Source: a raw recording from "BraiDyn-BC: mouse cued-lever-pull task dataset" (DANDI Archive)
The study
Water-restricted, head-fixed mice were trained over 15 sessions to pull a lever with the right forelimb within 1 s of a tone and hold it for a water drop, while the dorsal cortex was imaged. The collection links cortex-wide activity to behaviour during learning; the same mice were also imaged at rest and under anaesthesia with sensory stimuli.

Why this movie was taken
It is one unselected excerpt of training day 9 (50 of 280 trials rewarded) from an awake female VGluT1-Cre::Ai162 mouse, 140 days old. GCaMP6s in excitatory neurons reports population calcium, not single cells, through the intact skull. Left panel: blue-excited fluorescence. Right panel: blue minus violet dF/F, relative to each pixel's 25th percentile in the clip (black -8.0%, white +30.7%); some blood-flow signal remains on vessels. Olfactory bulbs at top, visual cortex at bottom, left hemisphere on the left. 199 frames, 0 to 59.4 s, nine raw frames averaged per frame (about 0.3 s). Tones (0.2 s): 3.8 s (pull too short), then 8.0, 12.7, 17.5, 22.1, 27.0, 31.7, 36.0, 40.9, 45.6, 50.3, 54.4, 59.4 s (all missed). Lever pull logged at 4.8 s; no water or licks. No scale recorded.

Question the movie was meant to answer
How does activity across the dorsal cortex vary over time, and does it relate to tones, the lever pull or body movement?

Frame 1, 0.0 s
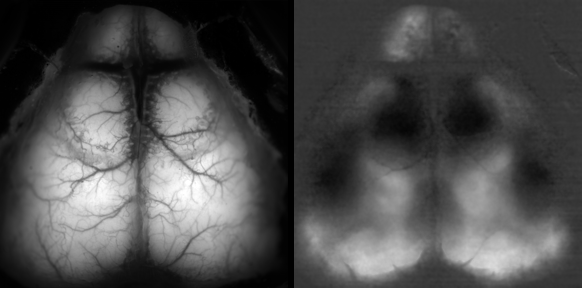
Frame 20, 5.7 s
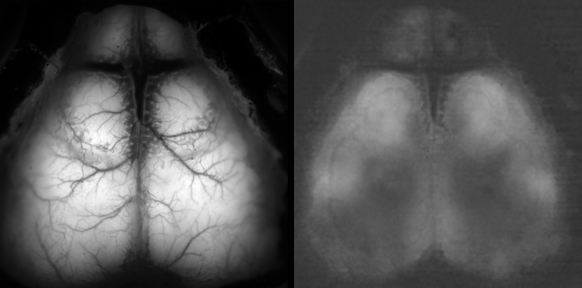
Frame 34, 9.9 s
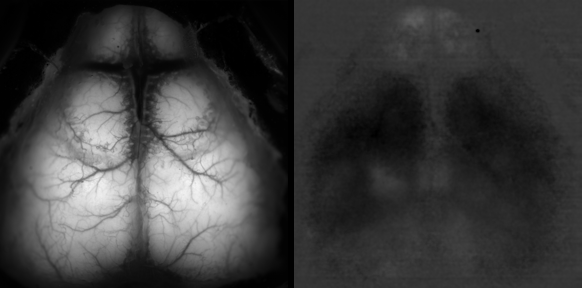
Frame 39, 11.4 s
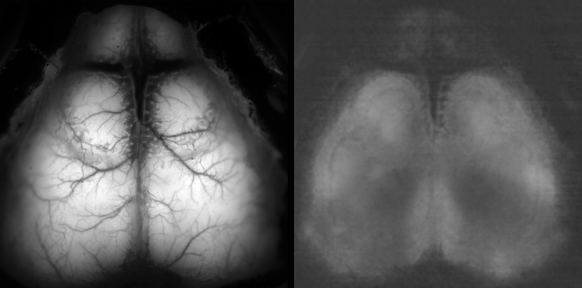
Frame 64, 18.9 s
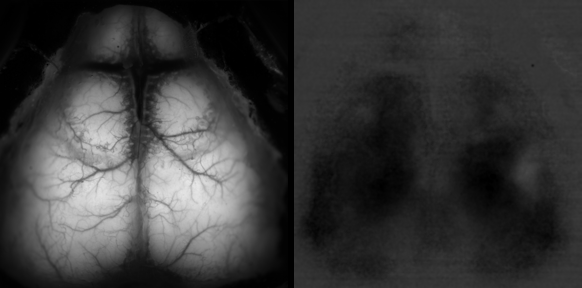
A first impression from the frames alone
One cortical map appears in both polarities: the same nodes light up as islands and drop out as holes. Seen: the round far-lateral domains and paired medial motor areas that are bright at 16.8, 35.4 and 59.4 s appear in nearly the same places as dark holes at 0.0, 32.4 and 46.5 s. The hindlimb–trunk domain does the reverse: it is a hole at 30.3, 57.6 and 59.4 s and a bright focus at 0.0 and 46.5 s. The far-lateral node goes from hole (46.5 s) to island (48.6 s) in about 2 s. Inference: much of the variation may be one signed axis, with the node actively suppressed when the posterior state is driven (competing thalamic or inhibitory control), rather than several independent networks. A whisker/snout network giving way to a body/visual one is plausible, but the face is not seen. The 39.9 s frame breaks the opposition, so the axis is not obligatory.

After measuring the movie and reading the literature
Whisker areas brighten or dim against body areas
In one awake mouse, the whisker-touch area sometimes glows as a bright spot and sometimes stays dark while body and visual areas light up; the largest dark episodes mostly but not always came with movement, and nothing here shows that the dark area is being actively switched off.

The pixels support the description, with two exceptions. A round far-lateral domain in each hemisphere is bright in four frames I measured and dark in five, with overlap across polarity (Dice 0.75 and 0.69) as good as within it. Hindlimb-trunk cortex does the reverse. The medial frontal node is loose (0.41-0.47) and retrosplenial cortex follows hindlimb. Re-basing pixels on the median or mean does not remove the overlap, and 0.3 s averaging could only blur it. The excerpt is small: three long dark events, one cut by the start of the clip.

The domain is probably whisker cortex; right whisker-pad stimulation in this mouse lit it in one of two trials.

The single-axis reading is not supported. Without global removal the far-lateral node correlates positively with all of dorsal cortex (minimum r 0.18), although medial frontal and visual cortex are uncorrelated and single frames truly diverge. Two components are needed. Linear surrogates with the same covariance give mirror maps at least as strong, so polarity reversal is generic.

Active suppression is not shown, and the best test went against it. In this clip the corrected minima of three of three long events lie below every ordinary trough, but in uncorrected blue 25-33% of ordinary far-lateral troughs are as deep. At rest, where movement was strongest, neither of two movement events went below the far-lateral floor even after full correction; one still event did. At 45 s the hole is itself 10% above baseline. Whether violet subtraction reveals or makes the deep minima cannot be settled from this file.

Movement explains part of the timing. Two of three long events here overlap raised movement, but the deepest does not, three of six high-movement bins have no event, and the correlation is not significant (r=-0.36, p=0.10). At rest in the same mouse the two largest events are the two movement bouts (r=-0.91; -0.60 in quiet bins). Hindlimb follows movement in five of five awake movies. The cause of the opposition is untested: no face video, no inhibitory or thalamic record.

The full map is seen in one mouse, two awake sessions. Three other mice lack the medial frontal-lateral pairing. A related frontal-lateral versus posterior map appears under anaesthesia (0.85 match), so the broad axis does not need movement.

The source paper text does not report it. Mirrored co-activation patterns and anticorrelation after global regression are known in mouse fMRI; only this example is left as new.

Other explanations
1. Active suppression of whisker and frontal nodes during movement (about 5%). FOR: here corrected far-lateral minima are -5.7 to -8.0%, below all ordinary troughs in 3 of 3 long events, and below 95-100% at half correction. AGAINST: in uncorrected blue 25-33% of ordinary far-lateral troughs are as deep. In the rest movie, where movement is strongest, 0 of 2 movement events go below the far-lateral floor even with full correction (8% and 12% of ordinary troughs as deep; -4.0 and -3.1% against a floor of -5.5%); the one that does, at 32.4 s, has no movement. Medial frontal gives the same answer (4% for both).
2. Suppression not tied to movement (about 10%). FOR: the deepest minima (0.0-0.9 s here, 32.4 s at rest) are outside movement bins. AGAINST: 0 of these are exceptional in uncorrected blue, so it rests on the violet subtraction; the estimated violet map shifts in the events. Fitted violet slope was negative (-0.23), so no correction strength can be chosen here.
3. One special signed axis or switch (about 5%). AGAINST: mirror correlation 0.90 for the far-lateral seed is below linear phase-randomised surrogates (0.95-0.99) and the median of other seeds (0.95). The far-lateral minus hindlimb histogram has one main peak with sparse tails; no formal test of bimodality was run. Two components are stable with events out (|r|=0.97).
4. Pure correction artefact (under 5%). AGAINST: the opposition is in uncorrected blue at 31.5 and 45.6 s (far-lateral 5.7-7.6, hindlimb 14.5-16.4, V1 22-26%). FOR a contribution: the estimated violet signal has a partly similar map.
5. Tone or lever response (under 3%). AGAINST: tone-aligned PC1 stays within 0.5 SD over 12 tones.

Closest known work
Nearest opened: PMC12948315 (passages), mouse fMRI: three co-activation patterns each with a mirror anti-pattern, and anticorrelations between default-mode and somatosensory regions after global regression. Same: mirrored maps, dependence on global removal. Differs: fMRI and model, no whisker-versus-hindlimb split, no movement. What is left as new is only the example: whisker node against hindlimb and visual cortex in GCaMP, one mouse, two sessions.
PMC5648115 (opened by passages): wide-field GCaMP6, awake and anaesthetised, connectivity always after global regression; anterior-posterior anticorrelation under anaesthesia at 0.4-4 Hz and not awake. Differs: no polarity flips described in the passages read.
PMC10120783 (opened by passages): wide-field calcium in locomotion; S1 nodes most active in steady walk. Same: movement-linked somatosensory activation. Differs: treadmill, no mirror maps.
PMC5328594 (opened by passages): consensus cortical motifs and seed maps after global subtraction. No sign-flip test in the passages read.
PMC6608481 and PMC9808917: tried, not in the open collection. PMC7869084: search abstract only, anticorrelated quasi-periodic patterns in mouse fMRI.

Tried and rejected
Tone locking (none). Mirror polarity as special (surrogates at least as mirrored). Baseline choice as the cause of shared borders (no). Violet subtraction as the whole cause (pattern present in uncorrected blue). Events as the only source (maps persist, opposition weakens). Suppression during movement (0 of 2 rest movement events below the far-lateral floor). Movement as the cause of every dark event (no). Medial frontal-lateral pairing in other mice (0 of 3). Could not be run: full sessions, face video, the recorded violet channel (only estimated by decoding the left panel and subtracting), polarity in the authors' own regression-corrected signals.

